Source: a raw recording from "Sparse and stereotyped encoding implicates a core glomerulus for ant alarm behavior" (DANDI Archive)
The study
The authors image odour-evoked calcium signals in the antennal lobe, the first smell centre of the brain, in living clonal raider ants (Ooceraea biroi). They ask how alarm pheromones are represented across glomeruli and how alike this is between individuals.

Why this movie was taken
It is one of many recordings in which different ants receive alarm pheromones, general odorants or solvent; here it is the negative control, paraffin oil alone, given from 2.3 to 7.3 s (caption timing). The ant is a worker 92-99 days into adulthood, expressing GCaMP6s in olfactory sensory neurons (ObirOrco-QF2, 15xQUAS-GCaMP6s; also ie1-DsRed). Two-photon imaging of the right antennal lobe; up is lateral, right is anterior, though the picture may be rotated or mirrored. Left: fluorescence, brighter when calcium rises. Right: rise over the first two volumes, black 0% or less to white +150%; falls are not shown. 40 volumes at 0.83 per second, 0 to 47.18 s; 0.385 µm per pixel. Each frame is a maximum projection of 8 of 33 planes, 15 µm apart, 35-140 µm deep, so depth is lost. Sideways shifts were cancelled; depth drift and bleaching were not, and movement can cause speckle, patches or bright edges at right. Dim planes were brightened at left.

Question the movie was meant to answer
Does fluorescence in the antennal lobe change around the time paraffin oil is given, and if so where and when?

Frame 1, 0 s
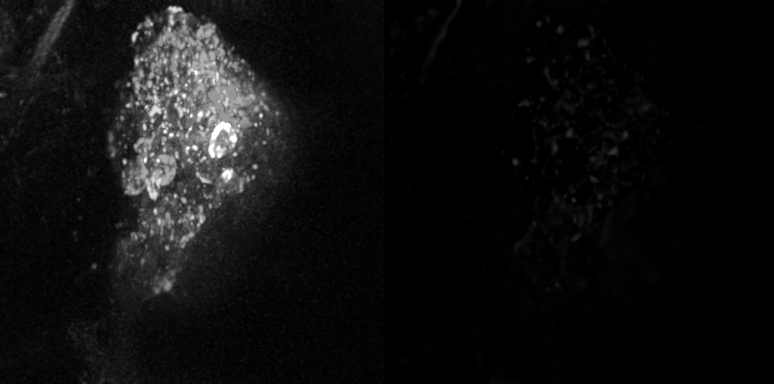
The antennal lobe is at rest here, about two seconds before the solvent arrives. GCaMP6s is expressed only in olfactory sensory neurons that make Orco, the co-receptor of the odorant receptors, so the picture shows their axon endings; projection neurons and local interneurons are present but unlabelled. Normally, odorant binding opens receptor channels in the antenna, spikes travel down the axons, and calcium enters the terminals, driving transmitter release onto projection neurons. In insects, axons sharing a receptor generally converge on one glomerulus, so an odour's identity appears as a set of active glomeruli; this species has roughly 500 (PMC11265976).

The packed bright puncta and small rounded clusters are sensory endings crowded into glomeruli, many superimposed by the projection. One glomerulus has an intensely bright rim around a dimmer centre, probably because axons terminate densely at its periphery; high resting calcium or strong reporter expression could also contribute. Brightness alone therefore does not mean activity. A lobed glomerulus has evenly bright solid parts, probably at the recording's ceiling, where a calcium rise could not show. The rise map holds only faint scattered flecks, with no glomerulus filled, as expected when this volume belongs to the baseline.

In related work from this laboratory, filtered air flows over held antennae throughout and part of it is diverted through the odour vial (PMC11265976). Paraffin oil therefore tests whether solvent vapour or the switching of the air stream excites these neurons, the reference against which alarm pheromone responses are judged.

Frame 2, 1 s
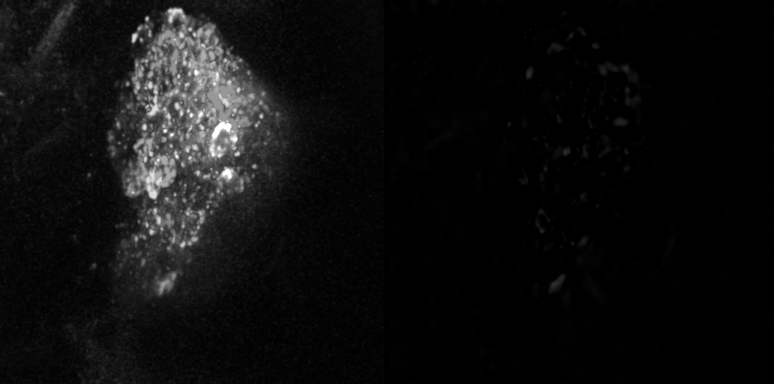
The sensory terminals stay at rest, still about a second before the solvent arrives, and no glomerulus lights up as a unit. The rim-bright glomerulus keeps its ring, although part of the rim is dimmer, while the bright endings beside the lobed glomerulus look broader. Many small puncta between them have changed their arrangement.

Such a mixture of gains and losses probably comes from the brain moving slightly in depth, carrying different endings into the sampled planes. Faint fibre-like structures outside the lobe change as well, which favours movement over neural activity. Muscle contraction or haemolymph pumping could cause it, but neither is visible here. Olfactory sensory neurons in other insects fire spontaneously, so small calcium fluctuations may be hidden in this flicker.

The flecks in the rise map now lie mostly in new places, as expected when these two volumes are themselves the baseline. They set a noise level: a solvent response should fill a recognisable glomerulus and last beyond one volume.

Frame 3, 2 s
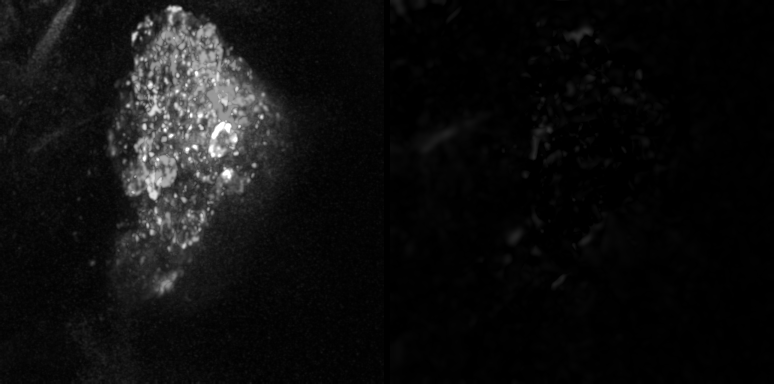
The sensory terminals remain essentially at rest as the solvent is due to begin. Volumes are about 1.2 s apart, so this third one falls close to the 2.3 s onset and may hold little or no exposure; its lack of response cannot yet show that paraffin oil is ineffective. It is also the first volume outside the baseline pair, so a real rise could now stand out, yet no glomerulus fills in the rise map.

The map instead shows scattered faint flecks, a short streak along one edge of the lobe and a weak band over a fibre-like structure outside it. That fibre lies beyond the glomeruli, where olfactory terminals are not expected, so its gain probably reflects slight brain movement, as may the edge streak. The rim-bright glomerulus looks more evenly ringed again, suggesting the earlier partial dimming was a passing shift or fluctuation rather than a lasting fall in calcium.

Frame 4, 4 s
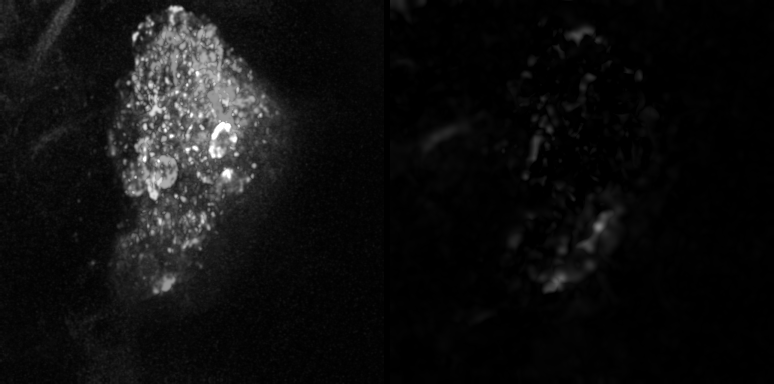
The first volume clearly within the solvent period brings a local gain at the narrow end of the lobe, but it does not yet look like a glomerular response. In the rise map it forms a broken crescent along one margin and a patch at the tip, much stronger than the earlier flecks, without filling a rounded glomerulus.

The timing fits paraffin oil or the switched air stream exciting some sensory terminals, so a weak calcium rise remains possible; in honeybees, clean air pulses alone activate glomeruli (PMC8691435). Slight movement of this end of the brain is the likelier cause: the same margin and tip already carried faint streaks in the volume near onset, and the small endings there are now rearranged, as if other axon branches had entered the sampled planes. The fibre outside the lobe also keeps its gain. Two other ants given paraffin oil in this study gain signal at about this time too, one of them across most of the lobe, so a jolt linked to stimulus onset is possible.

Elsewhere the terminals stay near rest, and the rim-bright and lobed glomeruli are little changed, arguing against a lobe-wide response. In this ant's recordings with alarm pheromones, solid glomerular gains become clear only at about 6-8 s and last well beyond 7.3 s, so a gain this early is not typical of an odour response.

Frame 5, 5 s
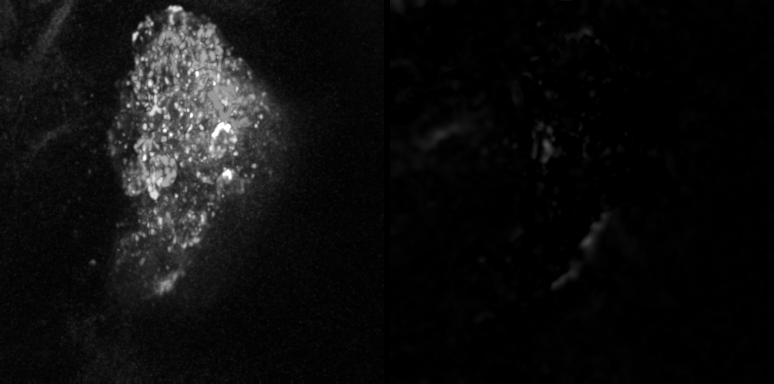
The local gain at the lobe's narrow end is collapsing while paraffin oil should still be flowing, which makes a sustained sensory response there less likely. The bright tip patch and broad crescent have shrunk to a thin, weaker strip following the lobe's border, as expected if the tissue edge is displaced, rather than calcium filling the terminals of one glomerulus. Sensory neurons can adapt during a stimulus, so a brief weak response is not excluded.

The rim-bright glomerulus supports movement: part of its ring has dimmed again, as it did before the solvent, while the rest stays bright. Its axon endings are probably moving in and out of the sampled planes. A small patch near the lobed glomerulus has also changed shape and place without filling a glomerulus, and the fibre outside the lobe still shows a faint gain.

Brain movement can reverse as quickly as calcium clears, so fading alone does not separate the two.

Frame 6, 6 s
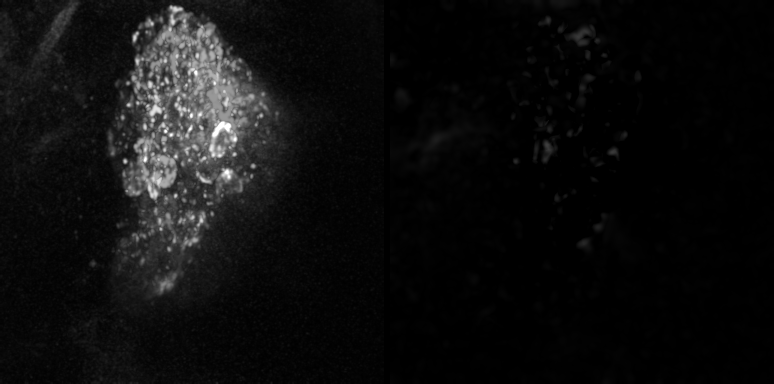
The sensory terminals still show no glomerular response about four seconds into the solvent, and the brain has probably shifted slightly in depth. The narrow-end gain has almost vanished before paraffin oil stops, with only faint remnants of its border strip, so any activity there was brief.

Scattered flecks now spread over the wide part of the lobe without filling a glomerulus, and several glomeruli are redrawn with them. The lobed glomerulus loses its notches and becomes a rounder ring with a dotted centre, the endings beside it shrink, and a curved rim sharpens below the rim-bright glomerulus. The rim-bright glomerulus itself regains some signal along its side and base, while the bright cap of another neighbour dims. Different slices through shells of axon endings would give such gains beside losses; calcium alone would not readily change outlines. Weak calcium changes in single endings could be hidden among them.

The small patch near the lobed glomerulus outlasts one volume. Persistence alone is weak evidence for odour-driven calcium, since a displacement can also last.

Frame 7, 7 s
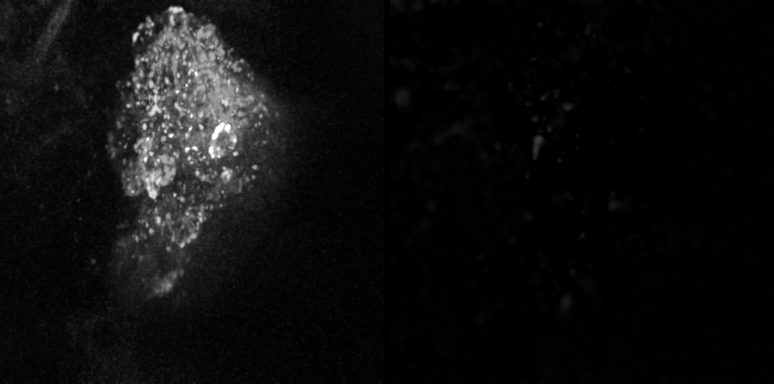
The sensory terminals reach the end of the solvent period without a recognisable glomerular response, and the brain has probably moved back toward its starting depth. This volume falls almost at the 7.3 s offset. In this ant's alarm pheromone recordings, solid gains in whole glomeruli are only just becoming clear at this time, so the next volumes matter as much as this one.

The rise map is emptier than one volume ago, with most scattered flecks gone and only a narrow patch persisting beside the lobed glomerulus. Structure reverses with it: the lobed glomerulus is notched again, the endings beside it brighten, and the curved rim that had sharpened breaks into separate puncta. The rim-bright glomerulus keeps its ring. Such exchange between neighbours fits axon branches moving through the sampled planes better than shared calcium entry.

The lobe as a whole is now about 10% dimmer than at the start, and the bright cap near the rim-bright glomerulus has faded further. Bleaching, drift or lower calcium could cause this, and the rise map cannot show it.

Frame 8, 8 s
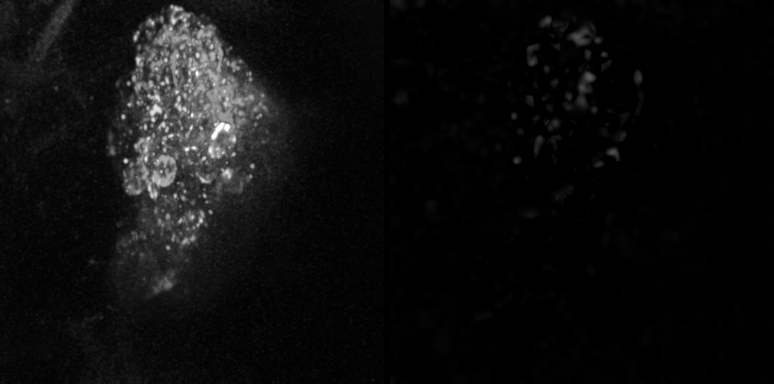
The first volume after the solvent stops brings the broadest gain so far in the wide part of the lobe, but the sensory terminals probably moved rather than fired together. The rise map gains many small patches and a broken line along the outer border, yet no whole glomerulus fills, and the narrow end stays nearly empty. In this ant's alarm pheromone recordings, by contrast, a few whole glomeruli are filled solidly by this time.

The glomeruli change in ways calcium alone would not easily produce. The lobed glomerulus again appears as a rounded ring with a dim, dotted centre, while the bright endings beside it shrink. A curved rim re-forms below the rim-bright glomerulus, whose own ring loses signal along one side. Different slices through each shell of axon endings would give this mixture, so the brain has probably returned, more fully, to the displaced position it touched at 6 s.

Some olfactory neurons in other insects respond when an odour ends, and a solvent response could also arrive late, so weak activity could be hidden here. Because the same arrangement appeared while the oil was still flowing, the end of the stimulus need not have made the ant move.

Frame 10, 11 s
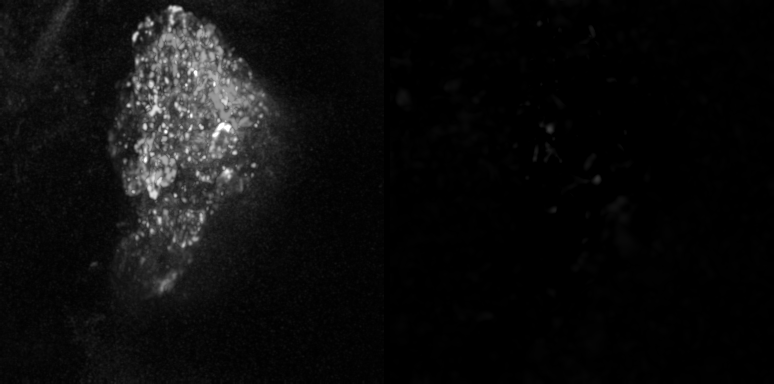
The broad gain that followed solvent offset reverses, and the sensory terminals return close to their baseline arrangement, so an off response now looks less likely. The gain weakened over one volume while keeping much of its pattern, then mostly vanished in the next, about 3.6 s after paraffin oil stopped. Only small flecks remain in the rise map, none filling a glomerulus.

Structure and signal reverse together. While the gain lingered, the ring-shaped glomerulus kept its smooth outline; as the gain vanished, that glomerulus became lobed again, the bright endings beside it broadened, and the curved rim below the rim-bright glomerulus broke into puncta. Calcium clearance could dim active terminals, but would not readily redraw several glomeruli at once. The brain has probably moved back toward its starting depth after holding a displaced position for about two volumes.

The return is incomplete: the rim-bright glomerulus keeps its intense cap, but the lower part of its ring is dimmer. Weak activity in scattered endings remains possible.

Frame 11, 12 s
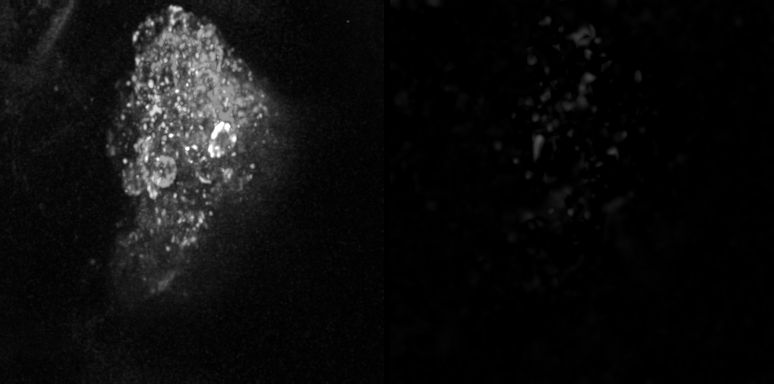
The brain has probably moved back into the displaced position it held just after solvent offset, and the sensory terminals show no clear odour response. About 4.8 s after paraffin oil stopped, the lobed glomerulus is again a rounded ring with a dotted centre, the bright endings beside it have shrunk, and the curved rim below the rim-bright glomerulus has re-formed. The narrow tip dims as the wide part gains scattered patches in the rise map, and the fibre outside the lobe loses a little more of its gain.

The same arrangement has now come and gone three times, beginning during the solvent, without following either its start or its end. This weakens both an off response and a movement triggered by the stimulus. It also falls when this ant's glomeruli stand filled in its alarm pheromone recordings, and none is filled here. Spontaneous muscle contraction or haemolymph pumping could move the brain, but a few episodes do not establish a rhythm.

The match is imperfect: the rim-bright glomerulus now has an almost complete, intense ring, whereas it lost one side before. Its rim is only patchy in the rise map, so most of this gain is recovery toward baseline; some calcium entry there remains possible.

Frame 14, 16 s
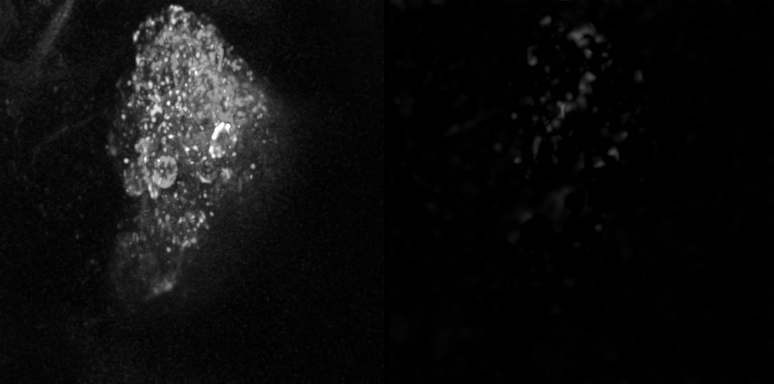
The brain now seems to hold its displaced position, and the sensory terminals show no new odour response, with paraffin oil off for about 8 s. The once-lobed glomerulus stays a rounded ring with a dotted centre in every volume of this interval, and the curved rim below the rim-bright glomerulus also persists. This hold of about 3.6 s outlasts the first episode, so a single short twitch or heartbeat-like pumping is less likely than a slower shift, such as sustained muscle tone or gradual settling of the brain.

The scattered gains in the wide part of the lobe persist in the rise map, with no glomerulus filling, which fits a lasting change in which axon endings are sampled. Some movement continues: the narrow tip brightens in the last volume with almost no gain above baseline, while a thin fibre outside the lobe becomes faintly visible. The rim-bright glomerulus loses some signal along its lower ring, so its earlier recovery was probably not sustained calcium entry.

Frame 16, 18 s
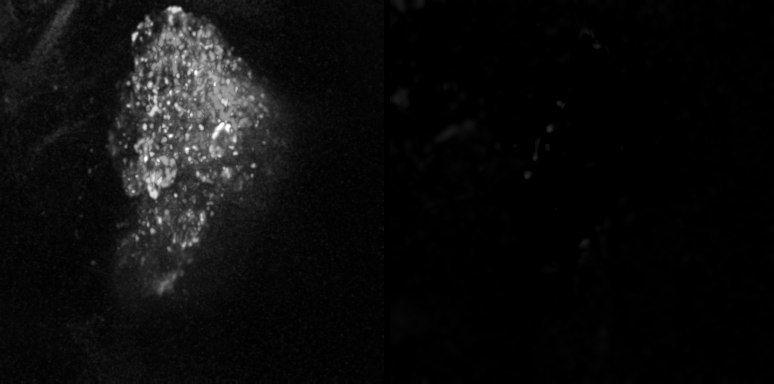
The brain has probably shifted back toward its baseline depth, ending the long displacement, and the sensory terminals still show no odour response almost 11 s after paraffin oil stopped. The displaced pattern held for one more volume, then reversed in the next: the ring-shaped glomerulus regained its lobed outline, the endings beside it brightened, and the curved rim below the rim-bright glomerulus broke into puncta. The scattered gains and the diffuse gain toward the narrow end vanished together, which a shared movement explains more simply than calcium clearing from many unrelated terminals at once.

This quick return makes my earlier suggestion of gradual settling unlikely. Two similar positions, held for different times, fit intermittent muscle tone better, though no muscle is visible.

The return is incomplete: the rim-bright glomerulus keeps its cap with a weaker lower ring, a short chain of small gains remains in the lobe, and the fibre outside stays above baseline. Local activity in that chain cannot be excluded.

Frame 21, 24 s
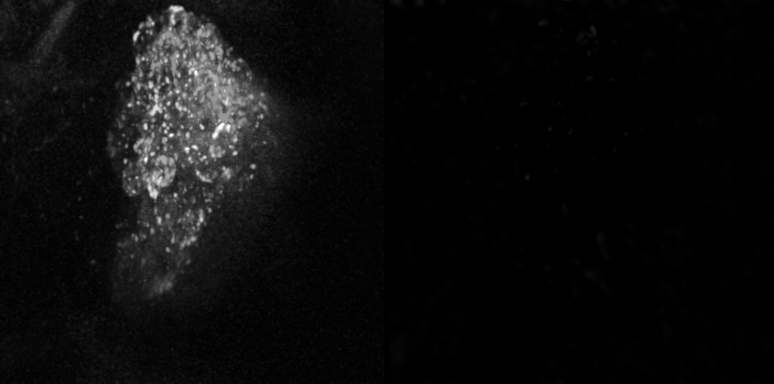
The sensory terminals show no clear gain over these six seconds, but the brain is not still: it stays mostly near its baseline position and then passes beyond it. The rise map is quiet partly because falls are hidden and the lobe is now about a fifth dimmer than at the start, so quiet does not mean steady.

About 13 s after paraffin oil ended the lobed glomerulus briefly rounds, the chain of gains returns and the rim-bright glomerulus shows a fuller ring, much as in a weak version of the displaced position. This reverses in the next volume. At about 23 s the arrangement has moved the opposite way, with the lobed glomerulus more deeply notched and the curved rim below the rim-bright glomerulus broken into puncta; in the last volume the rim partly re-forms.

The fibre outside the lobe also loses its gain. Because this fibre is not expected to carry olfactory terminals, its decline with the chain makes local calcium activity there less likely, though not excluded. A faint structure just beyond the narrow tip brightens for two volumes and vanishes, as it has done briefly before, again outside the glomeruli.

Different parts do not always change together, so the lobe may tilt or deform rather than move in depth as a whole.

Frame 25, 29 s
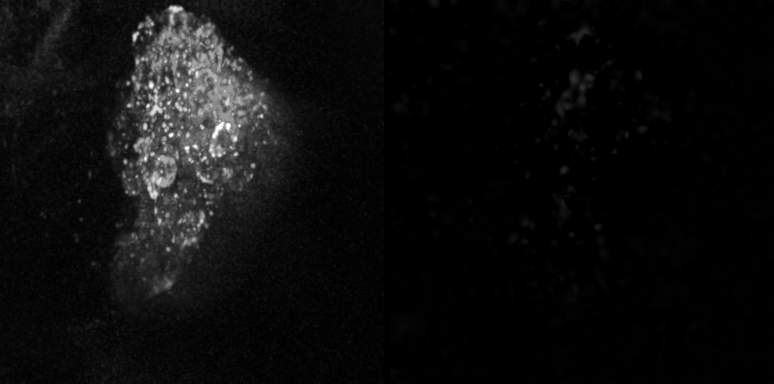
The brain is probably drifting back toward its displaced position, more gradually than before, and the sensory terminals show no odour response almost 22 s after paraffin oil stopped. The lobed glomerulus, still notched early in the interval, rounds over the next volumes into a ring with a dotted centre. The curved rim below the rim-bright glomerulus persists, and that glomerulus ends with a more nearly complete ring.

The rise map stays almost empty until the last two volumes. Patches then appear around the lobe's waist and mostly fade in the next volume, while gains in the wide part strengthen. This sequence could suggest spreading activity, but no glomerulus fills, and the glomerular outlines were already changing before the gains appeared. Uneven tissue deformation explains it better, though weak calcium entry in scattered endings remains possible. The slow approach means that gradual shifts, which I had judged unlikely, can contribute.

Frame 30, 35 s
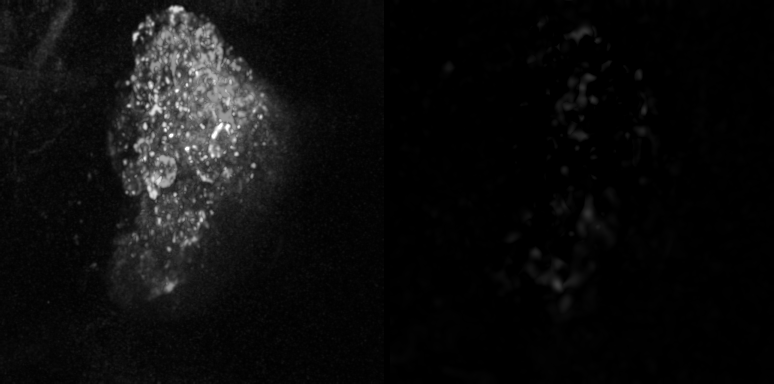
The brain probably hovers around its displaced position, slipping part of the way back and returning, while its narrower part continues to deform; the sensory terminals show no clear odour response almost 28 s after paraffin oil stopped. The once-lobed glomerulus is mostly a rounded ring with a dotted centre, but at 33 s its notches partly return, and the curved rim below the rim-bright glomerulus persists. The rim-bright glomerulus keeps its cap above a weaker lower ring.

Gains at the lobe's waist and in its wide part weaken together at 33 s, then strengthen together one volume later. This argues against the spreading activity I considered earlier and fits the same partial return. The waist gain twice partly surrounds a rounded dark spot without filling it.

In the last volume the wide part weakens while gains appear near the narrow tip, whose endings brighten. They recall, more weakly, the gain at 4 s, and now no stimulus is present, so that earlier gain need not have been caused by paraffin oil. Uneven movement explains these changes best, although a brief calcium rise in a few tip endings cannot be excluded.

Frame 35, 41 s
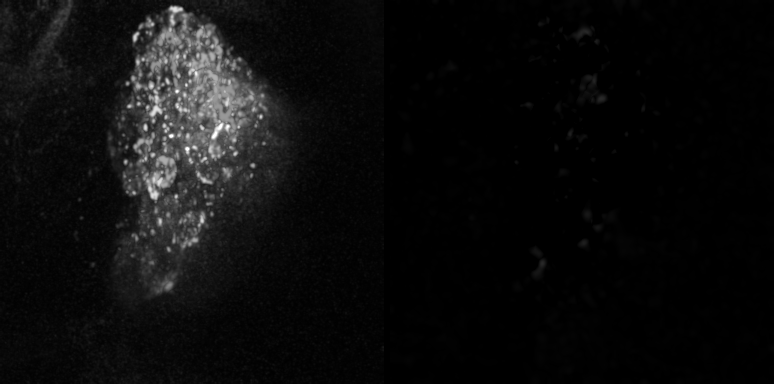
The sensory terminals still show no clear odour response almost 34 s after paraffin oil stopped, and the brain probably moves between its displaced position and a partial return. The once-lobed glomerulus keeps its rounded outline and dotted centre in some volumes, then looks more notched, with brighter endings beside it, at 40 s before rounding again. The curved rim below the rim-bright glomerulus persists, and that glomerulus keeps its cap above a weak lower ring.

The gain near the narrow tip collapses within one volume, as the tip endings dim. Those endings partly brighten again in the last volume, but the rise map holds only small separate patches there, then mainly a short crescent. Brief calcium entry in a few endings remains possible, but no glomerulus fills.

Gains in the wide part strengthen, weaken and strengthen again in successive volumes before thinning, roughly as the glomerular outlines shift. A faster body movement sampled only every 1.2 s could probably produce this; too few cycles are visible to show a rhythm. The lobe remains about 16-18% dimmer than at the start, so weak gains may be hidden, and the emptier map does not prove a return to baseline.

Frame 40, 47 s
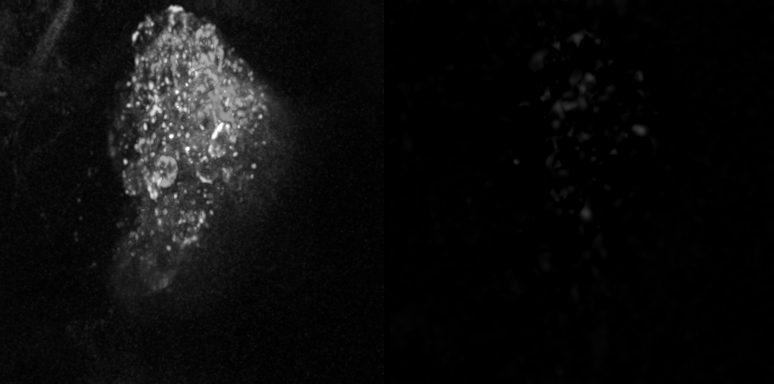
The sensory terminals reach the end of the recording, almost 40 s after paraffin oil stopped, without a recognisable glomerular response, and the brain ends in its displaced position. The once-lobed glomerulus is a rounded body with a dotted centre in the last volume.

Two slightly different arrangements alternate from volume to volume. In every second volume, gains in the wide part become more scattered, a patch at its outer edge strengthens, and the curved rim below the rim-bright glomerulus smooths, before partly reverting toward baseline. Body movement near half the sampling rate could do this. An artefact of alternate scans should be present from the start, but no such alternation runs through the first half of the movie. Calcium switching this regularly in many unrelated endings is less likely.

The crescent near the narrow tip fades unevenly, and the tip endings are dimmer at the end, from movement, bleaching or lower calcium.

Overall, the movie gives no clear evidence that solvent or a switch of air stream activated a glomerulus, and nothing resembles the filled glomeruli in this ant's alarm pheromone recordings, though weak or brief responses could remain hidden.

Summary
Olfactory sensory neurons carry odour information from the antenna to glomeruli in the antennal lobe, where calcium entering their axon terminals triggers transmitter release. GCaMP6s reports that calcium only in Orco-expressing neurons, so local and projection neurons are unseen. An odour response should raise signal across one or more whole glomeruli. In this ant's alarm pheromone recordings, such gains become clear at about 6-8 s and last beyond 20 s.

None did so recognisably here. During paraffin oil (2.3-7.3 s), a gain along the narrow end's margin and tip appeared at about 4 s, shrank at 5 s and nearly vanished by 6 s; a weaker one recurred at 35 s. Scattered gains spread through the wide part at 6 s, at 8-10 s, at 12-17 s and, with interruptions, from about 28 s, each time as the lobed glomerulus became a rounder ring with a dotted centre. The brain probably shifted in depth, sampling different axon endings. The lobe also dimmed by about 10% by 7 s and 18% by the end; other ants given oil dimmed similarly by the end, so bleaching probably contributes.

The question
Yes, fluorescence changes around the time of paraffin oil, but not in a way that identifies an odour response. The narrow-end gain (4-5 s) follows the tissue border and precedes the time when pheromone responses become clear. Two other ants given oil also gain signal at about 2-4 s, so a jolt or brief airflow response at onset is possible. The wide-part gains accompany redrawn glomerular outlines, begin before offset and return long after the solvent, which favours movement.

The movie answers the question partly. It shows no strong, sustained response filling a glomerulus. It cannot exclude weak, brief or inhibitory responses, because the baseline is two slightly different volumes, falls are hidden, some endings are probably at the recording's ceiling, depth is projected away and movement is uncorrected in depth. This is also one trial in one ant.

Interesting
1. One glomerulus has an intense rim around a dimmer centre, and another can appear as a ring. Sensory axons may terminate mainly in a shell, leaving the core to other neurons. I am moderately sure of the pattern, less of its cause. High-resolution stacks with synaptic and projection-neuron labels would test it.

2. A bright spot beside the rim-bright glomerulus holds steady to 5 s, falls to about 60% of its starting signal by 8 s, and ends near a third, much faster than the lobe dims. Falling spontaneous activity, inhibition, bleaching or drift could explain this; my confidence in a neural cause is low. Longer unstimulated recordings, analysed plane by plane beside a calcium-independent label, could separate them.

3. The lobe repeatedly visits similar displaced arrangements, held for one to several volumes, and alternates between two of them near the end. Intermittent muscle tone or body-fluid movement might shift the brain. I am fairly confident of movement, unsure of its source. Faster imaging with simultaneous body video, with and without muscle immobilisation, would test this.

